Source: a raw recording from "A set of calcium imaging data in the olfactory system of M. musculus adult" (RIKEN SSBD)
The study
In vivo two-photon GCaMP imaging of the adult mouse olfactory system (sensory neuron cell bodies, their axon terminals in glomeruli, and mitral/tufted cells), comparing activity during nasal airflow and during odors.

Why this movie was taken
It is one of a series of repeated trials on field posterior2 at airflow rates 100, 200 and 300 (probably mL/min), apparently to compare rates and trials; this is rate 300, trial 4. It shows mitral/tufted cell dendrites in olfactory bulb glomeruli, labelled with GCaMP (variant not recorded; brighter when calcium rises). Both panels show the same 509 x 509 µm field, 1.99 µm per pixel. Left: fluorescence in gray, fixed contrast, lightly smoothed. Right: dF/F against the mean of 0-9 s, 4 µm blur: black no change, red +30%, yellow +80%, white +150% or more, blue -25%, cyan -50%. 104 frames, 0.429 s apart, 3-frame running mean, 0.0-44.2 s of 45 s. Airflow times are not recorded; onset near 13 s is only inferred from other sampled trials, and the end is unknown. Motion and bleaching are uncorrected, detector offset is not subtracted, and single sniffs cannot be resolved; fast flicker or banding may be aliasing.

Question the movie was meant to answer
Does calcium in mitral/tufted dendrites change during nasal airflow at this rate, and if so where, when and in which direction?

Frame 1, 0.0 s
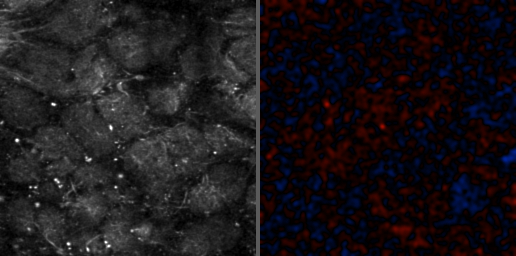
The mitral and tufted cells of the olfactory bulb send tufted apical dendrites into glomeruli, seen here as rounded patches of neuropil roughly 50-130 µm across, the large central one stretching to about 170 µm. Darker gaps between them probably hold periglomerular cell bodies and vessels, and the brighter strands are probably dendrite trunks crossing between glomeruli. The small, very bright puncta could be dendrites cut end-on or autofluorescent debris, so their brightness alone does not indicate activity.

In other work, each glomerulus collects axons from sensory neurons expressing one odorant receptor. Those axons release glutamate onto the tufts, while periglomerular and short-axon cells supply inhibition. Sensory neurons also respond to mechanical force, and mitral/tufted cells can follow nasal airflow (PMC3027679), so airflow alone can excite some glomeruli, while lateral inhibition or loss of tonic drive could lower calcium in others. The trial probes that balance, with GCaMP reporting calcium that enters the dendrites through synaptic receptors and voltage-gated channels.

At this moment the tufts are near their resting calcium. Most of the dF/F map is fine mottling around zero. One glomerulus in the posterior2 field sits about 5% below its baseline mean and a central group 3-4% above, probably reflecting ongoing breathing-related or spontaneous drive, although slow drift could also contribute. No glomerulus is strongly activated.

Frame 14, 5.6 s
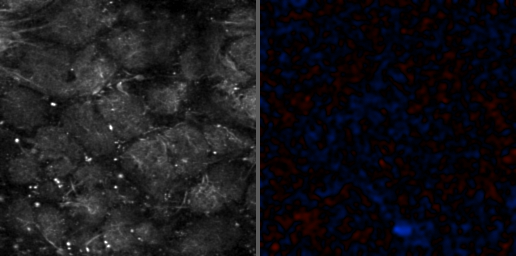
The tufts of one small glomerulus near the lower edge of the field lose calcium before the inferred airflow onset. They start slightly above their 0-9 s mean, cross it by about 2.6 s, and by 3.9-5.6 s are clearly below it, as the bright patch in the raw fluorescence fades. Neighbouring neuropil and puncta hold steady, so bleaching or a shift of the whole field is an unlikely cause. Probably a spontaneous burst in its mitral/tufted cells is ending, with pumps and exchangers clearing calcium over seconds. In other work, gap junctions and glutamate spillover synchronise sister cells, which could explain why the patch falls as a unit. Withdrawn sensory drive or periglomerular inhibition would look the same.

Another glomerulus, above the large central one, swings weakly below and then above its mean before settling, and the low one noted at 0.0 s has recovered, which argues against steady drift there. Resting calcium therefore fluctuates separately in individual glomeruli, and later airflow responses must exceed that.

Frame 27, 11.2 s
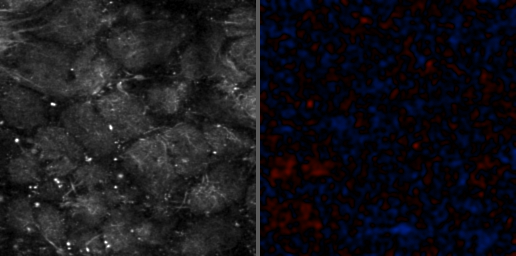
The small glomerulus near the lower edge regains its calcium and loses it again. Its tufts climb back from the 5.6 s trough, sit 5-8% above their mean at 6.9-8.6 s as the raw patch brightens, then fall below it again by 9.4-9.9 s and stay about 10% low to 11.2 s. The earlier fall was therefore part of a recurring fluctuation, not simply one burst ending. The tuft network probably alternates between shared excitation and periglomerular inhibition or weaker sensory drive, although breathing-locked activity sampled this slowly could alias into the same slow swing.

Several glomeruli at the lower left gain a little calcium at nearly the same time, each reaching only 3-5% above its mean between 10.3 and 11.2 s, while most of the field stays near baseline. They may share input, such as sensory axons with similar breathing-related drive. The rise precedes the inferred onset and is no larger than earlier swings in these same glomeruli, so it cannot be credited to airflow and could be independent fluctuations that happen to coincide.

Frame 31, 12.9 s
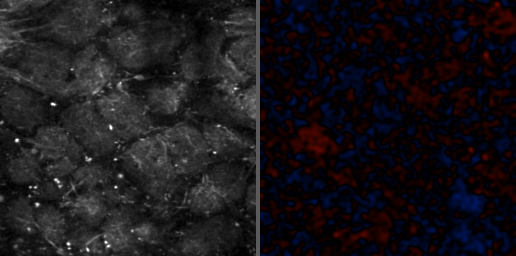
The small calcium rise at the lower left moves on instead of building into a shared response. The outer patches ease from about 5% to 1-3% above their means by 12.9 s, while one rounded glomerulus just above them climbs to about 7%. This weakens the suggestion of common input driving these glomeruli together. Their mitral/tufted cells may be active at different moments, but changes this small are close to the spontaneous swings seen earlier, and breathing-locked calcium sampled line by line could also alias into an apparent movement.

The brightly textured glomerulus at the lower right sits about 5% below its mean at 12.4-12.9 s, as it did at 10.3-10.7 s, so its calcium is fluctuating, probably through varying sensory drive or periglomerular inhibition. The small glomerulus near the lower edge meanwhile returns to its mean, consistent with its recurring swings. Weak rises of 2-5% appear at the upper right and above the central glomerulus, but no field-wide activation begins by 12.9 s. With the inferred onset only now due, these mixed changes still look like ongoing activity rather than an airflow response.

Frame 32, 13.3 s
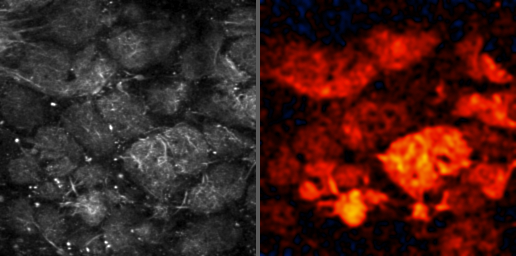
The mitral/tufted cells now respond strongly: within one frame interval, calcium rises almost together in many glomeruli, far beyond the earlier swings. The tufts of the large central glomerulus gain roughly 40-55%, and a small one at the lower left gains about 60% as its radiating dendrites brighten. The timing fits the inferred airflow onset, and the other trials of this field step up within one frame of the same time, as a scheduled stimulus would make them. Mechanically sensitive or breathing-driven sensory axons probably release glutamate, with dendritic spikes and external tufted cells amplifying calcium entry.

Raw outlines stay put and gaps between glomeruli remain dark, which argues against motion. Thin processes light up beside the tufts, so calcium also rises in dendrite trunks, while dark holes inside the central glomerulus are probably vessels or unlabelled cells.

Input strength probably differs: the patch leading at 12.9 s is now only weakly raised, while the lower-right glomerulus reverses its dip. The apparent strength also grows from the first-scanned rows to the last, so the silent uppermost neuropil was probably scanned just before onset rather than being unresponsive. The running mean can make the rise appear one frame early.

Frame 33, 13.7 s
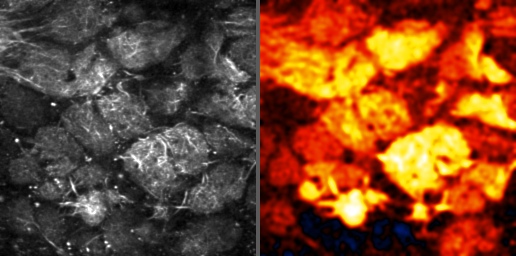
Airflow-timed excitation now spreads to most of the field, and the mitral/tufted tufts already responding gain much more calcium. The central glomerulus and the small one at the lower left reach roughly 100-140%, the upper glomerulus about 90% and the large upper-left ones about 65%. Two neighbours above the central glomerulus climb from weak to about 60%, their fine dendrites standing out in the raw fluorescence. Receptor input and dendritic spiking probably admit calcium faster than it is cleared, although the running mean stretches any abrupt step across frames.

The uppermost neuropil now rises too, one frame behind the rest, so it is responsive after all; its earlier silence was probably scan timing.

One glomerulus at the left gains only about 6% beside strongly active neighbours, so drive remains glomerulus-specific. Neuropil along the lower edge, below the bright lower-left glomerulus, slips below its mean; the clearest fall, about 7%, is in the small glomerulus that was swinging before airflow. Lateral inhibition through short-axon and periglomerular cells could explain this, as could lost tonic drive, but so could another trough in those swings.

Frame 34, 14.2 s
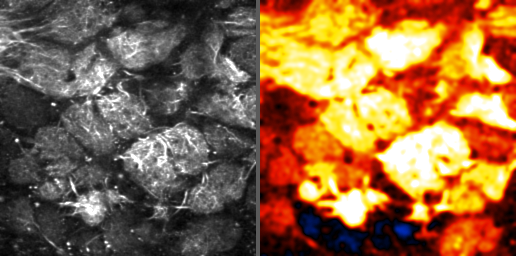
The mitral/tufted tufts reach close to their full response, within about a second of its start. The central, upper, two right-hand and bright lower-left glomeruli stand near or above 150%, where the map saturates, while the pair above the central one climbs to roughly 110%. Calcium has risen in three nearly equal steps in many tufts, which is what a three-frame mean makes of one abrupt rise, so entry was probably complete within one or two scans rather than building steadily. Synchronous receptor input with dendritic spiking would load the tufts that fast.

Strong and weak responders largely keep their ranking. The neuropil just right of the central glomerulus stays near 35%, and the left glomerulus reaches only about 10%. Sensory drive therefore probably differs by glomerulus, with no sign of uniform spread. Darker gaps also rise modestly, perhaps from fine processes or out-of-focus light from bright tufts.

Neuropil along the lower edge falls further as excitation grows, by about 15% in its small glomerulus, now as low as its earlier troughs, and about 5% beside it. Lateral inhibition or reduced sensory drive would both fit, but the earlier swings still prevent a firm conclusion.

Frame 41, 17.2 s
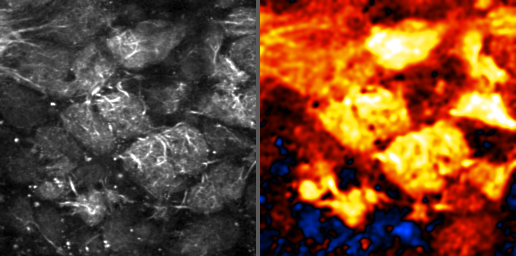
The mitral/tufted tufts pass their calcium peak and begin to recover, each glomerulus at its own pace. Raw fluorescence crests nearly together at about 14.2-15.0 s. The central glomerulus and the pair above it then ease to roughly 80%, and the upper-left tufts fall faster, to about 50%, while the upper and right-hand glomeruli remain well above 100%. A shared clearance or indicator decay would not easily give such different rates, so sensory drive probably adapts or inhibition builds locally.

Weak responders lose nearly all of their rise. The small patch between the bright lower-left and central glomeruli drops from about 50% at 14.2 s to its mean by about 17 s, and the neuropil right of the central glomerulus falls to about 4%.

Suppression at the lower edge broadens and outlasts the peak. Its small glomerulus holds more than 20% below its mean, deeper and longer than any swing before airflow, and the glomerulus farther left holds about 11% below. The same places fall in the other trials at this rate, so this is part of the response. Slow inhibition could do it; yet imaging of glutamate found that such suppression usually mirrors a drop in glutamate (PMC8059884), which favours lost tonic drive.

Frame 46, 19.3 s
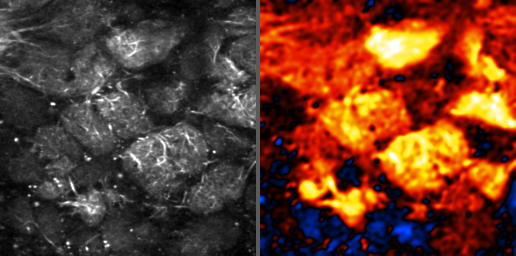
The mitral/tufted tufts separate into sustained and fading responders. The central glomerulus stops declining and holds near 75-80% for about two seconds, dipping slightly at 17.6 s and recovering by 18.9 s. The upper and right-hand ones stay near 120-130% until 18.9 s, when the upper one begins to slip. Calcium held this long probably needs continuing entry, so sensory drive or self-sustaining dendritic excitation likely persists. Slow clearance or indicator decay alone should give a steady fall. This favours airflow still being on, though it does not prove it.

The pair above the central glomerulus no longer acts as a unit: the right member falls to about 50%, the left only to about 70%. The upper-left tufts ease to about 35%, and the weakly active glomerulus at the lower-right edge loses half of its small rise by 17.6 s. Receptor adaptation, transmitter depression or local inhibition could each produce these differences.

A small glomerulus at the extreme right edge goes the other way. After a brief early response of about 40% that had nearly vanished by 15.4 s, its tufts climb again to about 40%, so its drive builds while others adapt.

The suppressed neuropil along the lower edge stays down without recovering, consistent with maintained inhibition or reduced tonic drive.

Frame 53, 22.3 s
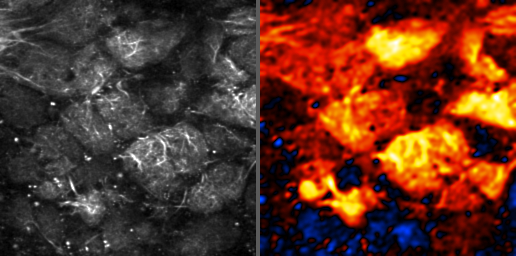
The mitral/tufted tufts stay excited about nine seconds after the rise, but their plateau wavers: strong responders dip together and then partly recover. The upper glomerulus falls from about 117% to 87% by 20.6 s and returns to about 100% by 21.9 s. The right-hand one follows the same course, from about 125% to 89% and back to 102%, and the central, bright lower-left and pair glomeruli show smaller versions. Calcium that rises again must be re-entering, so sensory drive persists and varies, perhaps as breathing or nasal flow changes. Airflow offset is not evident.

A few tufts drift separately. The small glomerulus at the extreme right edge keeps building, to about 60%. The one between the upper and central glomeruli loses most of its residual rise, ending within about 5% of baseline. Neuropil to the right of the central glomerulus dips only about 4% below its mean near 21 s, too little to interpret alone. Suppression along the lower edge persists. Lateral inhibition could widen this contrast, but in weakly driven tufts adaptation, lost tonic drive or uncorrected bleaching could produce similarly small falls.

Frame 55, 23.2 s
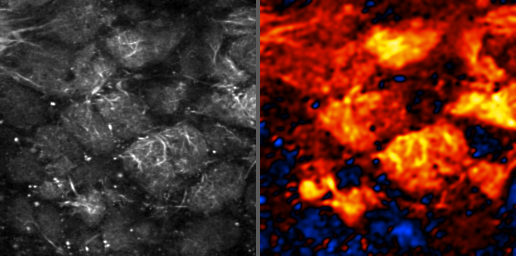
The mitral/tufted tufts leave their plateau, and the strong responders now lose calcium together. In under a second, the central glomerulus falls from about 64% to 48% and the upper one from 92% to 70%, and the lower-left and right-hand tufts ease alongside them, while the pair above the central one and the upper-left tufts decline less. The shared dip near 20.6 s reversed within about a second, so the direction alone is not decisive here. The other trials of this field, at this and lower rates, also collapse at 23-24 s, which a breathing pause would not repeat. The likely cause is the scheduled end of airflow about ten seconds after the rise, with pumps and exchangers clearing calcium once entry slows.

Within the central glomerulus, calcium stays highest along the branching dendrites as the finer neuropil between them fades. The textured lower-right glomerulus drops from about 23% to 8%.

Suppressed neuropil along the lower edge does not rebound yet, so any inhibition or lost tonic drive there outlasts the start of this decline.

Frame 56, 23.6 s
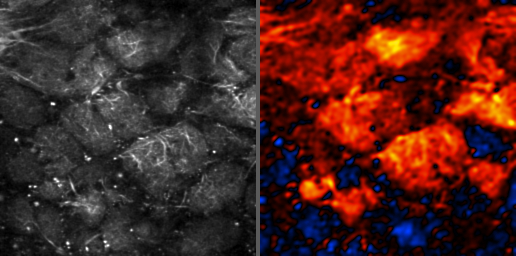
The mitral/tufted tufts keep losing calcium together, which strengthens the case for a shared drop in sensory drive. The right-hand glomerulus falls from about 85% to 60%, the central one to roughly a third above its mean, and the upper and lower-left tufts to about 50%. This is faster than any change on the plateau, as expected if entry slows and pumps and exchangers dominate. Airflow ending is now the likeliest cause. The central glomerulus's thick dendritic branches, the last to stay high at 23.2 s, now fade toward the surrounding neuropil.

Weak responders fall as well. The textured lower-right glomerulus loses its last rise, with patches below its mean, and the neuropil right of the central glomerulus slips to about 7% below and fills in. If active neighbours were inhibiting it directly, it should recover as they decline. Its deepening suggests slower inhibition or lost tonic drive, although less out-of-focus light from fading neighbours could also unmask it.

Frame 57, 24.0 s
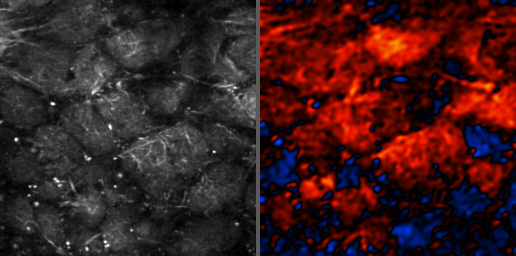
The mitral/tufted tufts continue their shared calcium fall. The central glomerulus drops to about 17% on average, with its lower part nearing baseline while branches along its upper margin stay near 30%. The right-hand and upper glomeruli fall to roughly 35%. Three successive frames of decline across strong responders look like clearance after drive drops, so airflow ending remains the likeliest cause.

Weakly driven tufts now diverge. The textured lower-right glomerulus slips below its mean across most of its area, and the neuropil right of the central glomerulus deepens to about 10% below. At the lower left, however, suppressed neuropil below the bright glomerulus climbs from about 7% below its mean to just above it, with neighbouring patches up by 8-9%, while the small glomerulus along the lower edge is only beginning to recover, still about 16% down. These rises are as small as the swings before airflow, but the same patches turn upward at this moment in the other trials at this rate, so they are probably tied to the fall in drive. Release from lateral inhibition or the return of tonic sensory drive could each lift them.

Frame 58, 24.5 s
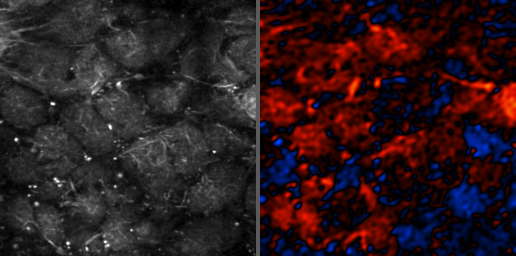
The strongly driven mitral/tufted tufts are now near rest, and the shared calcium fall is almost complete. The central glomerulus averages about 5%, keeping more only in dendrites along its upper-left margin, while the upper glomerulus falls to about 16%. The small glomerulus at the extreme right edge behaves differently: it had fallen to about 27% with the rest, but now rises to 40%, so calcium is entering again. The thin process beside it keeps about 40% and is not rising, perhaps because a thicker dendrite clears calcium more slowly.

Other weak responders also rise. The left glomerulus that stayed near baseline during the peak gains about 18%, with the rounded one below it at about 16%, and the lower-left rebound reaches about 20%. Opposite changes argue against bleaching or a field-wide focus shift. These rises recur at this time in repeated trials, so returning spontaneous activity is an unlikely cause; release from lateral inhibition or an offset response in sensory input fits better. The textured lower-right glomerulus sinks to about 12% below its mean, so the rebound is not general.

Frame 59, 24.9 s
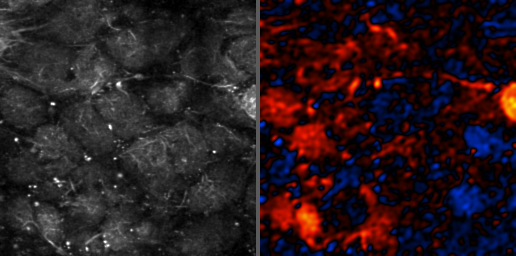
Several glomeruli carry a local calcium rise forward while the large responders finish recovering. The small one at the extreme right edge climbs from about 40% to 65%, and a small one left of the formerly bright lower-left glomerulus doubles from about 21% to 43%; both brighten in the raw fluorescence. The thin process beside the right-edge tufts does not rise, so new entry appears confined to the tuft.

The lower-left riser was held below its mean during the response and turns upward as its neighbours fall, as release from inhibition would predict, although sensory axons silenced during airflow and active afterwards would look the same. The right-edge one was already excited before the fall, so it needs an offset response or a further increase of drive. Spontaneous bursts fit poorly, because both rise at this time in repeated trials. A general return of breathing drive also fits less well, because most glomeruli stay quiet: the central one keeps only faint signal in its upper branches, the upper one fades further, and the right member of the pair above the central one dips below its mean. The left glomerulus holds near 20%, while the textured lower-right one stays low.

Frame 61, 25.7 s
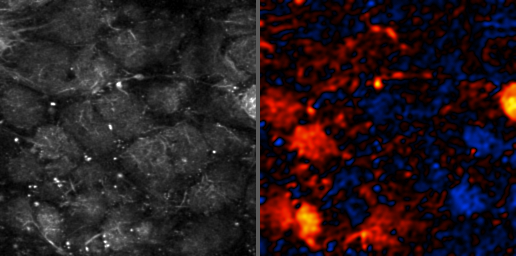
A few glomeruli keep the late calcium rise going after the main response has ended. The small glomerulus at the lower left climbs from about 43% to 56%, all of it by 25.3 s, then levels; its neighbour on the left reaches about 24%, and the patch along the lower edge about 22%. The right-edge tufts continue to about 80%. The left glomerulus holds near 20% and the rounded one below it grows to 28%, filling in more evenly. Rises sustained for over a second suggest continuing excitation, such as repeated bursting of mitral/tufted and external tufted cells, rather than one brief spike.

The central glomerulus now reaches its baseline, losing its last branch signal. The process beside the right-edge tufts fades where it lies nearest them, supporting entry confined to the tuft, although slight movement affects so thin a structure.

An offset response or release from inhibition after airflow remains the best account of the late risers, since their sizes and times repeat closely between trials. Yet the lower-right glomerulus and the neuropil right of the central one stay 10-15% below their means, so recovery from suppression is glomerulus-specific.

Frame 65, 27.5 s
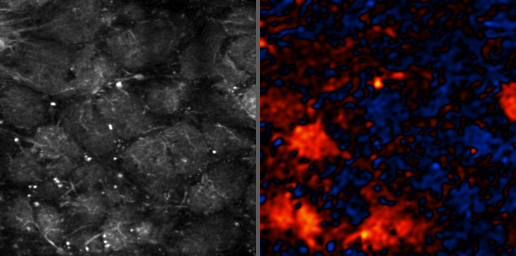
The late-rising glomeruli fall out of step, as some mitral/tufted tufts lose calcium while others keep gaining it. The right-edge tufts drop from about 80% to 33%, and the small lower-left glomerulus from 56% to 40%. The rounded glomerulus below the left one crests at about 37% near 26.6 s before easing. A broad patch along the lower edge climbs to about 29%, and the small glomerulus at its edge, so deeply suppressed during the response, goes from 14% to 28% above its mean.

Most of these delays are properties of the glomeruli, not chance bouts: in repeated trials the right-edge and small lower-left ones also crest near 25-26 s and the lower-edge ones some seconds later. One offset of airflow can therefore start rises of different latency, probably set by how fast local inhibition lifts or sensory drive returns. The rounded glomerulus's early crest is less repeatable and may include spontaneous activity.

Suppression in the textured lower-right glomerulus partly lifts, from about 14% to 7% below its mean, while the neuropil right of the central one stays about 9% low. The central glomerulus stays near baseline, so breathing-related drive has not returned everywhere.

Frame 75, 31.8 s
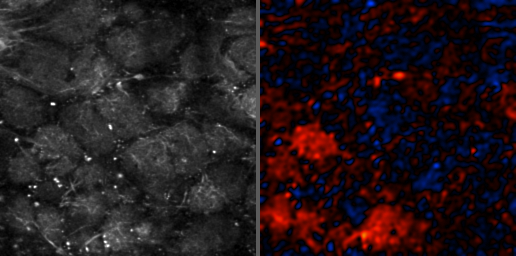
The late-rising glomeruli wind down at different times, so this phase ends without a shared fall. The small lower-left glomerulus declines first, from about 40% to 16%, and the right-edge tufts fall from 33% to 9% with a brief recovery near 29.2 s. The lower-edge patch, its small bright glomerulus and the rounded glomerulus below the left one instead hold about 30% until 30-31 s before easing to roughly 20%. Indicator decay alone cannot hold calcium up for five seconds, so excitation, perhaps external tufted bursting, probably admits calcium throughout and then wanes. The decline is similarly slow in repeated trials, as a gradual return to resting balance after airflow would be.

The left glomerulus, weak throughout, fades to about 6%. A small round glomerulus above the central one rises by about 10% at 30.5-30.9 s before subsiding, a brief, separate swing like the activity before airflow. The textured lower-right glomerulus dips slightly at 28.8 s before reaching its mean, and the neuropil right of the central one also recovers to near its mean, so suppression there has lasted only some five seconds beyond the main response.

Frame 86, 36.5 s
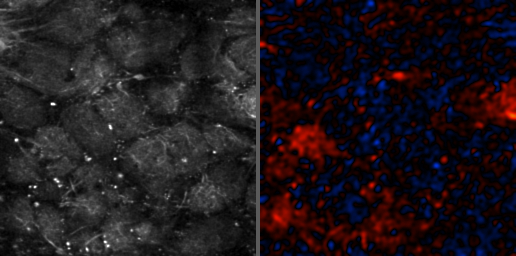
The right-edge tufts start a second local bout after the post-airflow rise has faded. They recover gradually from about 8% to 20%, and 35% in their brightest part, by 36.5 s, with weaker signal reaching the neuropil beside them. The other trials show no matching rise at this time, so recurrent bursting or fluctuating sensory drive is likelier than a delayed airflow effect.

The small glomerulus at the lower edge also resumes its own swings. Its tufts climb from about 15% at 32.2 s to 30% at 34.3 s, then collapse to 3% by 36.0 s, while the broad patch around it eases to about 9%. The low neuropil beside the patch stays about 5% below its mean as it fades, so active inhibition from that patch is an unlikely cause. The rounded glomerulus below the left one holds near 20% before easing to 14%, and a small one at the upper right rises weakly at 33.5-34.8 s and subsides.

The textured lower-right glomerulus stays near its mean, while the central one stays quiet. Activity therefore remains specific to each glomerulus, with no second field-wide response.

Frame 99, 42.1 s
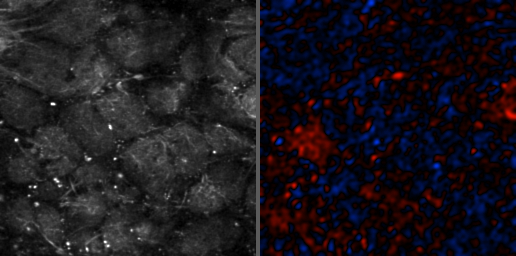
The rounded glomerulus just below the left one becomes the most active in the field, with its own bout of excitation. Its mitral/tufted tufts strengthen from about 14% at 36.5 s to 24% by 37.8 s and then ease to about 16%, while the neuropil just below joins weakly at 39.5-40.3 s. Between 40.3 and 41.2 s both lose calcium, the lower part to near baseline and the upper to about 10%. A staggered start with a shared end suggests locally sustained excitation, probably ended by periglomerular inhibition or a drop in common drive.

The right-edge tufts end their second bout by about 38.2 s and recover only slightly, to 10%, at 42.1 s. The small lower-edge glomerulus, which had fallen to 3%, returns to about 15% around 39.5 s and falls to baseline by 42 s, so its swings continue. The small lower-left glomerulus fades to about 4%, and the small upper-right one rises by about 10% near 39.5 s and subsides, as it did at 33.5-34.8 s. Such recurring, unsynchronised bouts fit ongoing activity better than one delayed airflow effect. The central glomerulus stays quiet.

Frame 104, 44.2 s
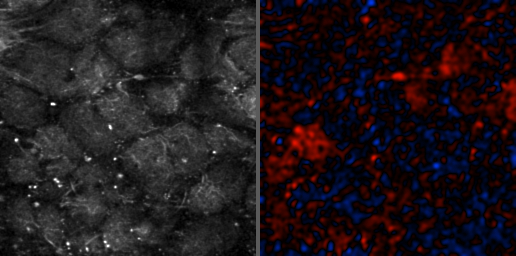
The upper-right mitral/tufted tufts start another small bout, the third in about ten seconds. They emerge from baseline at 42.5-42.9 s, reach about 10% on average by 43.3 s, twice that in their brightest part, and hold to the end. A small glomerulus above the central one follows weakly, at about 5-10%. The thin process running toward the upper-right tufts also brightens, perhaps because calcium rises in a connecting dendrite, but a slight focus shift could reveal so fine a structure, and the swelling on it was already raised.

The rounded glomerulus below the left one regains a little calcium, from about 10% to 14%, joined by neuropil beside and below it. Probably fluctuating sensory drive and local inhibition keep resetting each tuft network separately.

The trial therefore closes with weak, unsynchronised bouts and a quiet central glomerulus, much like the activity before airflow. Such late bouts do not line up between repeated trials, in contrast to the stimulus-timed changes, and so are probably spontaneous.

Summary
Mitral and tufted cells send dendritic tufts into glomeruli, where sensory axons excite them and local interneurons inhibit them. GCaMP reports the resulting calcium. Before 13 s, a few glomeruli fluctuated separately. At 13.3-13.7 s, calcium rose almost together in many glomeruli, probably within one or two scans. The strongest, including the central, upper, right-hand and bright lower-left ones, reached about 150% or more, while the left one gained only about 10% and neuropil along the lower edge fell below its mean. From about 15 to 22 s, responses declined at different rates, several onto wavering plateaus with a shared dip at 20.6 s and partial recovery, which suggests continuing, varying calcium entry. From 23.2 to 24.5 s, strong responders fell together, probably because airflow ended. As they fell, calcium rose in the right-edge, left, lower-left and lower-edge glomeruli, each with its own delay, and faded over many seconds, while the textured lower-right glomerulus and the neuropil right of the central one dipped for several seconds. Weak, unsynchronised bouts continued to 44.2 s, with the central glomerulus quiet.

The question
The movie answers this well for this field. Calcium clearly changes: increases dominate, beginning at 13.3-13.7 s, peaking at about 14-15 s and ending in the shared fall at 23.2-24.5 s. The central, upper, upper-left, right-hand and bright lower-left glomeruli respond most. Decreases are weaker: the small glomerulus at the lower edge holds just over 20% below its mean and one farther left about 10%, throughout the response; after it, the lower-right glomerulus and the neuropil right of the central one fall 10-15%. A third phase follows, with calcium rising in several weakly driven or suppressed glomeruli. The field shifts by only about 1-2 µm, and opposite changes in neighbours argue against motion or bleaching as the main cause. Airflow was not recorded, but three other trials at this rate repeat the onset, the shared fall, the suppression and the late rises in the same places at nearly the same times, so all four are probably driven by the stimulus. One trial each at rates 200 and 100 began with similarly strong rises but sustained less in the central glomerulus (about 45% and 13% at 16-22 s, against 78-87% at 300), which suggests rate affects persistence; single trials cannot establish it.

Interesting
1. Some glomeruli suppressed during the response rise as it ends. The small lower-left one goes from about 10% below its mean to 56% above, and the small lower-edge one from 23% below to about 30% above. Others, at the left and right edge, rise late without prior suppression. Confidence is high that this follows the end of the response, since it repeats in every trial compared, but low for the cause. Release from inhibition is possible; so is sensory input silenced and then rebounding, since suppression in these cells usually mirrors reduced glutamate (PMC8059884). Test: vary airflow duration, image glutamate at the tufts, and block GABA receptors.

2. Glomeruli that rise together adapt differently. The upper and right-hand ones stay high, the upper-left one fades early, the pair above the central one diverges, and a small one at the right edge fades and then builds during airflow. Receptor adaptation or local inhibition could set these time courses. Confidence is high for the difference, low for mechanism. Test: image sensory terminals and tufts simultaneously.

3. The lower-right glomerulus is excited to about 80%, then falls up to 15% below its mean from about 24 s for several seconds. This could be lingering inhibition or reduced tonic drive. Confidence is fairly high for the undershoot, which exceeds its earlier 5% dips and recurs between trials, and low for the cause. Test: faster imaging with recorded breathing, plus silencing of periglomerular cells.

